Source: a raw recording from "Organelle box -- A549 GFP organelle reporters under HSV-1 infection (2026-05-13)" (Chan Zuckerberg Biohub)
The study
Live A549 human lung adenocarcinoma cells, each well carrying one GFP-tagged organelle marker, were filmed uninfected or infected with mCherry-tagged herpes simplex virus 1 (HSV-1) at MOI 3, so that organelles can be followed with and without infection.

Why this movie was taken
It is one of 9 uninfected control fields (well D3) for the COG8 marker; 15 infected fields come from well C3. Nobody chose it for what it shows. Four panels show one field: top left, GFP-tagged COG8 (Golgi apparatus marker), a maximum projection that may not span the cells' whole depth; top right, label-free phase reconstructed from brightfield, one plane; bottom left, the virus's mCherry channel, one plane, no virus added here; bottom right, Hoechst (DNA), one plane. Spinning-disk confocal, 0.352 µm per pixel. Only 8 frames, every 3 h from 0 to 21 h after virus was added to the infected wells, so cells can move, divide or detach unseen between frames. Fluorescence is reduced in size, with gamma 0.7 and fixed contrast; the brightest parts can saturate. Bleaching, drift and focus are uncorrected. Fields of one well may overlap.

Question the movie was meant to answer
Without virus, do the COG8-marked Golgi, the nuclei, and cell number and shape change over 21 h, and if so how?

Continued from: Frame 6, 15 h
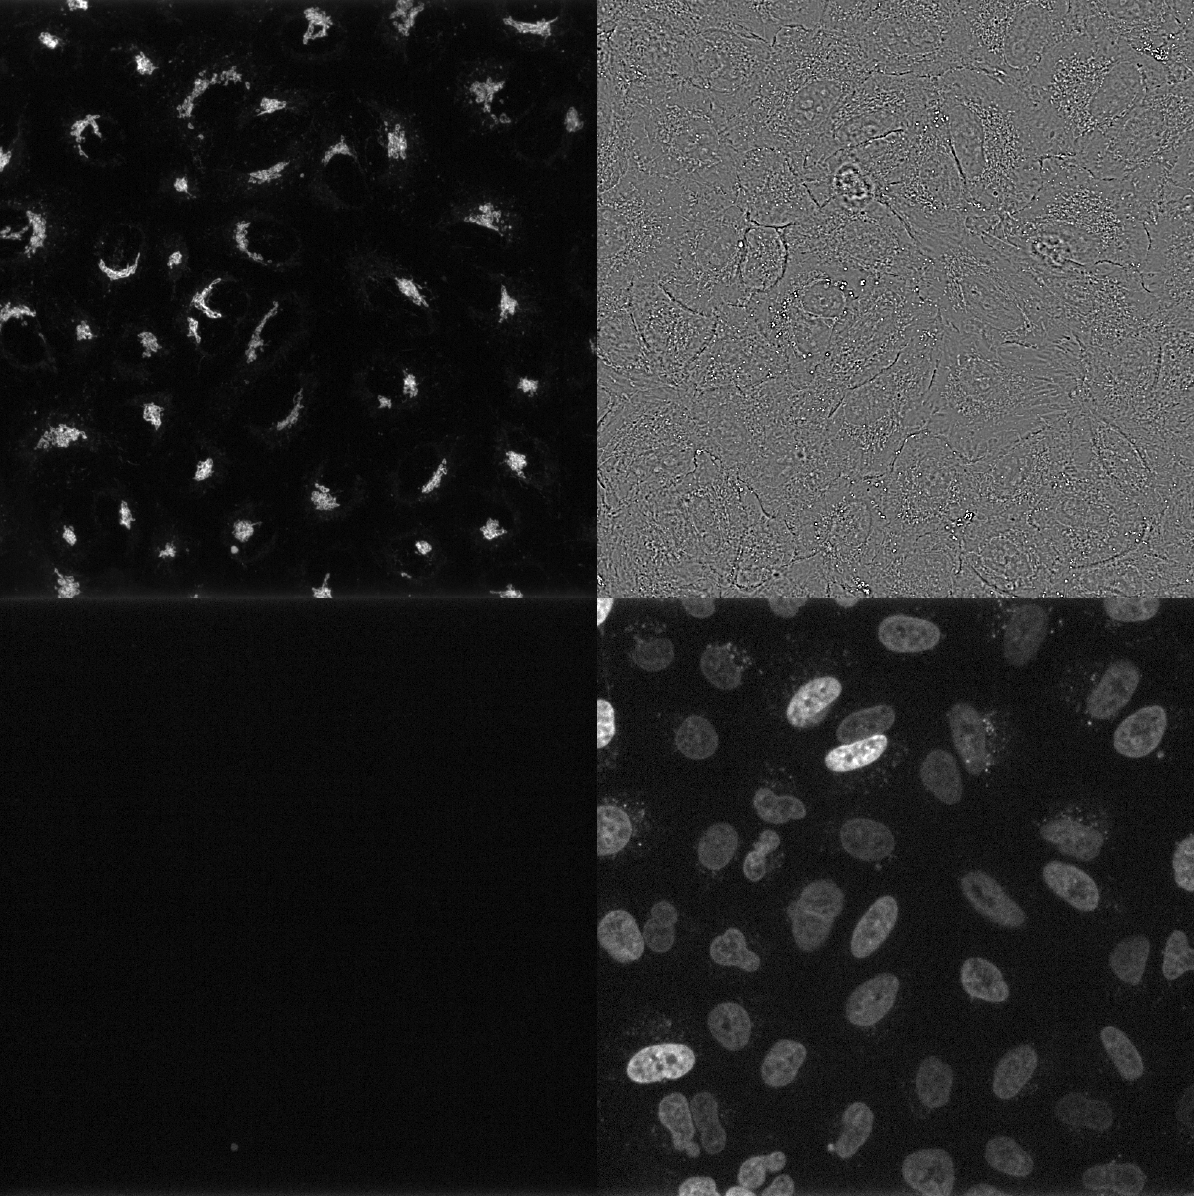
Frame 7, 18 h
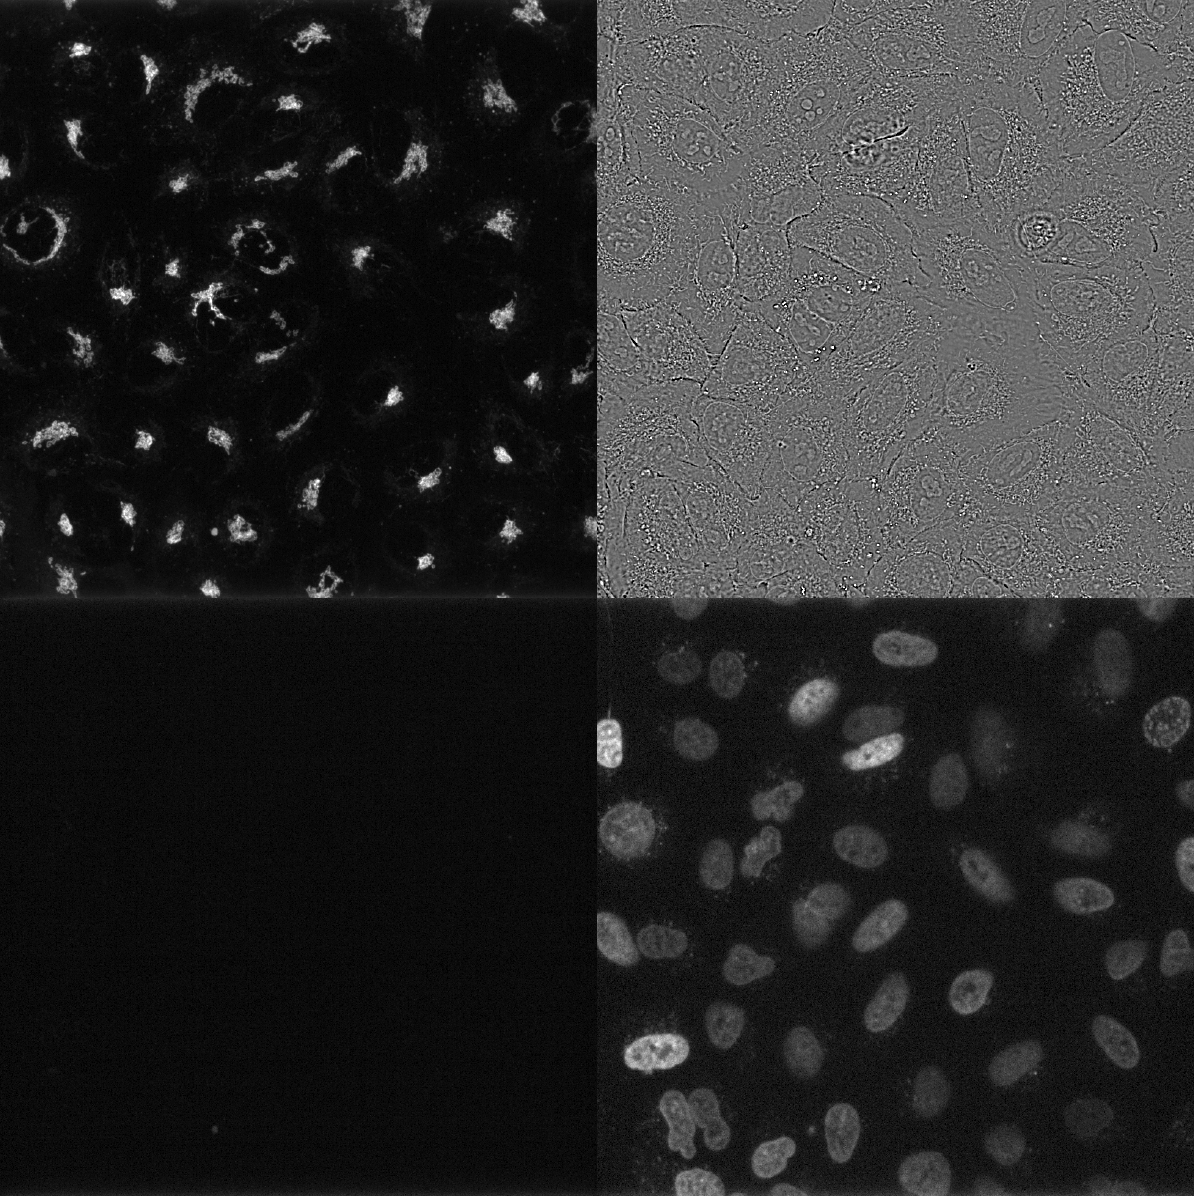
In a confluent sheet with no clearly mitotic nucleus, interphase cells are opening and closing their Golgi ribbons, and one may be approaching division. Near the upper right edge, a compact COG8 patch has become a thin, dim ring around a nucleus whose chromatin is now coarsely speckled, fitting late G2 or early prophase, though focus could add to the speckling. At the left edge, a large round nucleus has moved fully into view within a COG8 ring, perhaps also G2.

In two central cells, crescents have become an open, broken ring and a branched star, without chromosome condensation. Yet two other cells have drawn an arch or crescent back into a patch with no sign of division, so Golgi spreading alone does not predict mitosis.

Nuclear shape is similarly changeable: the two-lobed nucleus at the left is now nearly oval, and a mitotic daughter is smoother, while two central nuclei remain folded. Some nuclei are dimmer and blurred, probably lying outside the plane.

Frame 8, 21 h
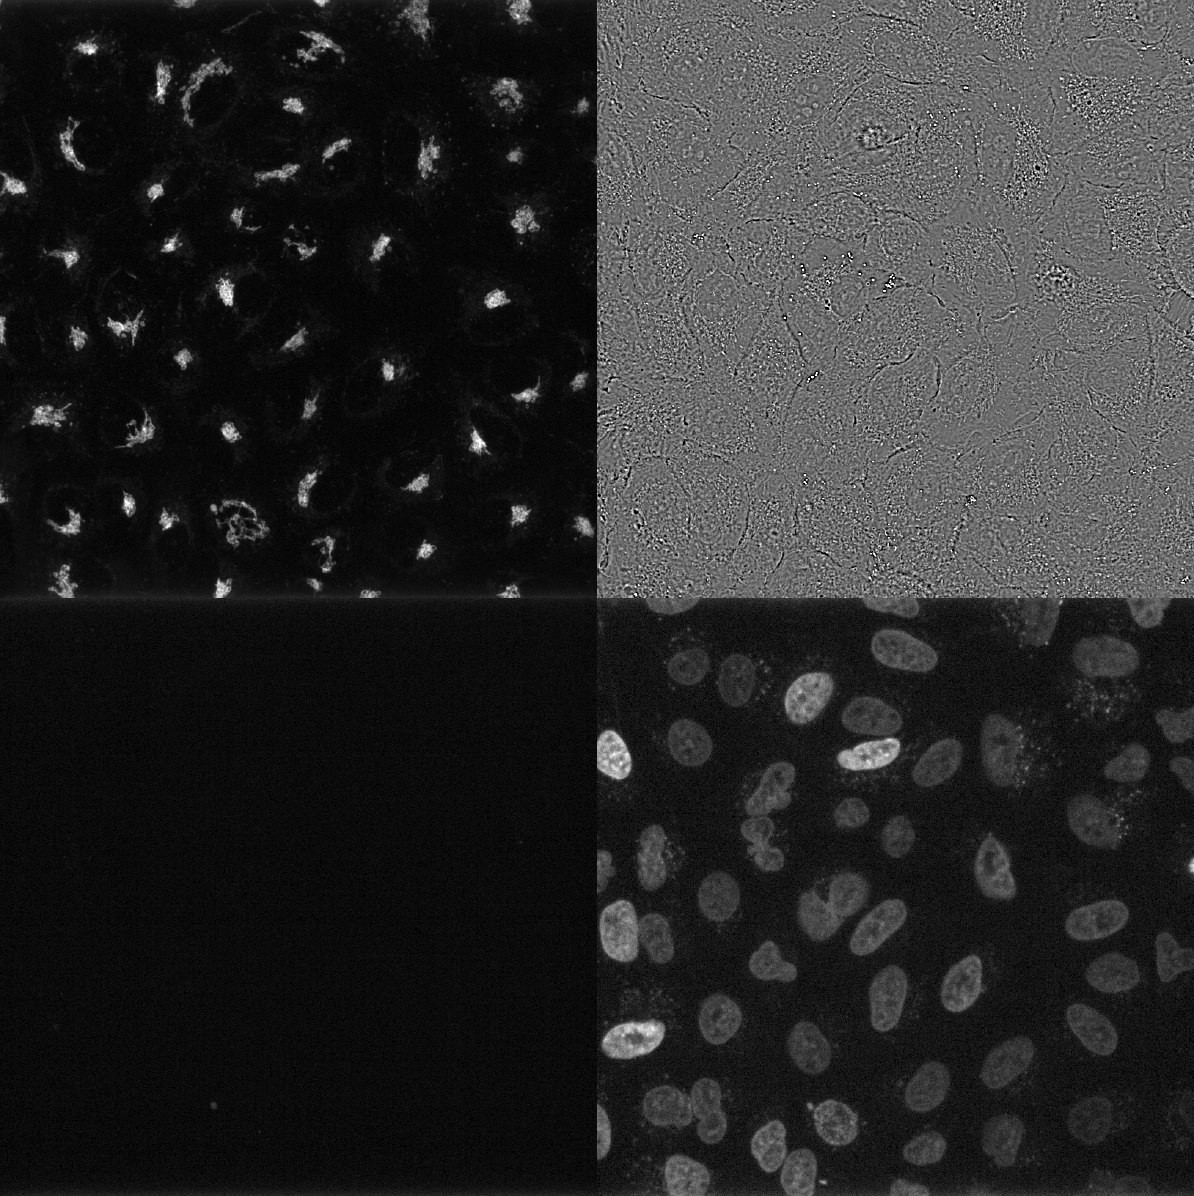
Division continues in the confluent sheet, with one cell caught in mitosis and probably three divisions passed unseen. At the right edge, a nucleus that was uncondensed at 18 h has given way to a very bright chromatin mass in a rounded cell with COG8 in scattered puncta; the field edge cuts it off, so its stage is uncertain. Confluence has therefore not stopped cells from rounding up and dispersing their Golgi.

The central cell with the broken ring has given way to two small nuclei, one with a compact patch and the other with COG8 still in pieces. At the left edge and upper right edge, the ringed nuclei are replaced by smaller or lobed ones with compact COG8 nearby, supporting the G2 or early prophase reading, although migration at the edges could confuse the pairing.

In contrast, the central branched star has contracted to a patch beside the same overlapping nuclei. A newly formed ring may thus be a better sign of coming mitosis than branching, but it is not sufficient: earlier, the Hoechst-bright cell at the lower left kept a single nucleus from 3 to 9 h after its COG8 encircled it. Near the bottom, a compact Golgi has unravelled into a looped network over a newly speckled nucleus, which may be approaching mitosis.

Two central nuclei remain deeply folded, so their irregularity is persistent. Several blurred nuclei have sharpened, supporting a focus effect. Without virus, cell number rises while Golgi opening remains local and reversible.

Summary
Uninfected A549 cells grow into a closed sheet while each cell remodels its COG8-marked Golgi, most strongly around its own division. In interphase, COG8 usually sits in one juxtanuclear patch or crescent. In other work, microtubules and dynein hold this ribbon together.

At 0 h, a late mitotic pair carries scattered COG8, and by 3 h each daughter has a compact Golgi. At 9 h, two cells probably in prometaphase keep COG8 clusters amid puncta, and one at late anaphase or telophase has only faint puncta; by 12 h, all have interphase daughters with gathered or gathering COG8. A cell in mitosis at 12 h has divided by 15 h, and another is mitotic at the field edge at 21 h. Several other divisions probably fell between frames.

Spreading cells shrink the cell-free area from about 16% of the field at 0 h to 2% at 9 h, and close it by 15 h. Two other uninfected fields of this well close by 12 h. From 15 to 21 h, the confluent sheet still divides, while some interphase cells open and close their Golgi without dividing. The virus channel shows no cellular signal.

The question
Yes, all three change; the movie answers partly.
- Golgi: COG8 disperses and recovers with mitosis (0–3, 9–12 and 12–15 h), and some interphase cells open it reversibly (15–21 h). The population shows no lasting fragmentation.
- Nuclei: They condense, divide and re-expand; some lobed nuclei smooth while others stay folded (0, 12, 15, 21 h).
- Number and shape: Visible nuclei rise from roughly 33 to 57. Those cut by the field edge rise from about 5 to 17, so entry from outside contributes an unknown share; nuclei wholly inside rise from about 27 to 40. Cells spread until confluent (0, 6, 12, 15 h), with transient rounding at mitosis.

Three-hour gaps, single-plane nuclei and one field limit the timing, rates and cell pairing.

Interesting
1. Newly opened COG8 rings may often precede division but do not predict it alone. Three ringed cells at 18 h probably gave pairs by 21 h, whereas a branched Golgi recompacted. Against a simple rule, a lower-left cell kept one nucleus from 3 to 9 h after COG8 encircled it, and a cell in another field of this well held a COG8 ring around one undivided nucleus from 9 to 21 h. Some rings could be ribbon unlinking, which in other cells occurs in G2 and is needed for mitotic entry (PMC10941482); others may be a stable layout. Confidence is low, because pairing is inferred. Test with a FUCCI reporter and 5–10 min imaging.

2. Some nuclei stay irregular for many hours. The upper 9 h daughters remain folded at 21 h, a lower-left pair is lobed from 0 to 21 h, and a central cell seems to keep overlapping or multilobed nuclei throughout, with one main Golgi cluster. Missegregation, failed cytokinesis or weak lamina could explain this. Persistence is fairly certain; cause is not. Test with H2B and membrane markers, lamin staining and chromosome FISH.

3. Hoechst brightness is cell-specific and lasting (3–21 h). The two bright neighbours hold roughly three to over five times the typical nuclear signal in one plane, with nuclei only slightly larger, so replication alone cannot explain them. Other cells hold cytoplasmic Hoechst puncta. Differences in dye efflux by ABCG2, which removes Hoechst from cells in other work (PMC5381900), ploidy or lysosomal trapping are possible. Confidence is high for the pattern, low for the mechanism. Test with ABCG2 inhibition, DNA staining after fixation and LysoTracker; without this, Hoechst intensity should not be read as DNA content.

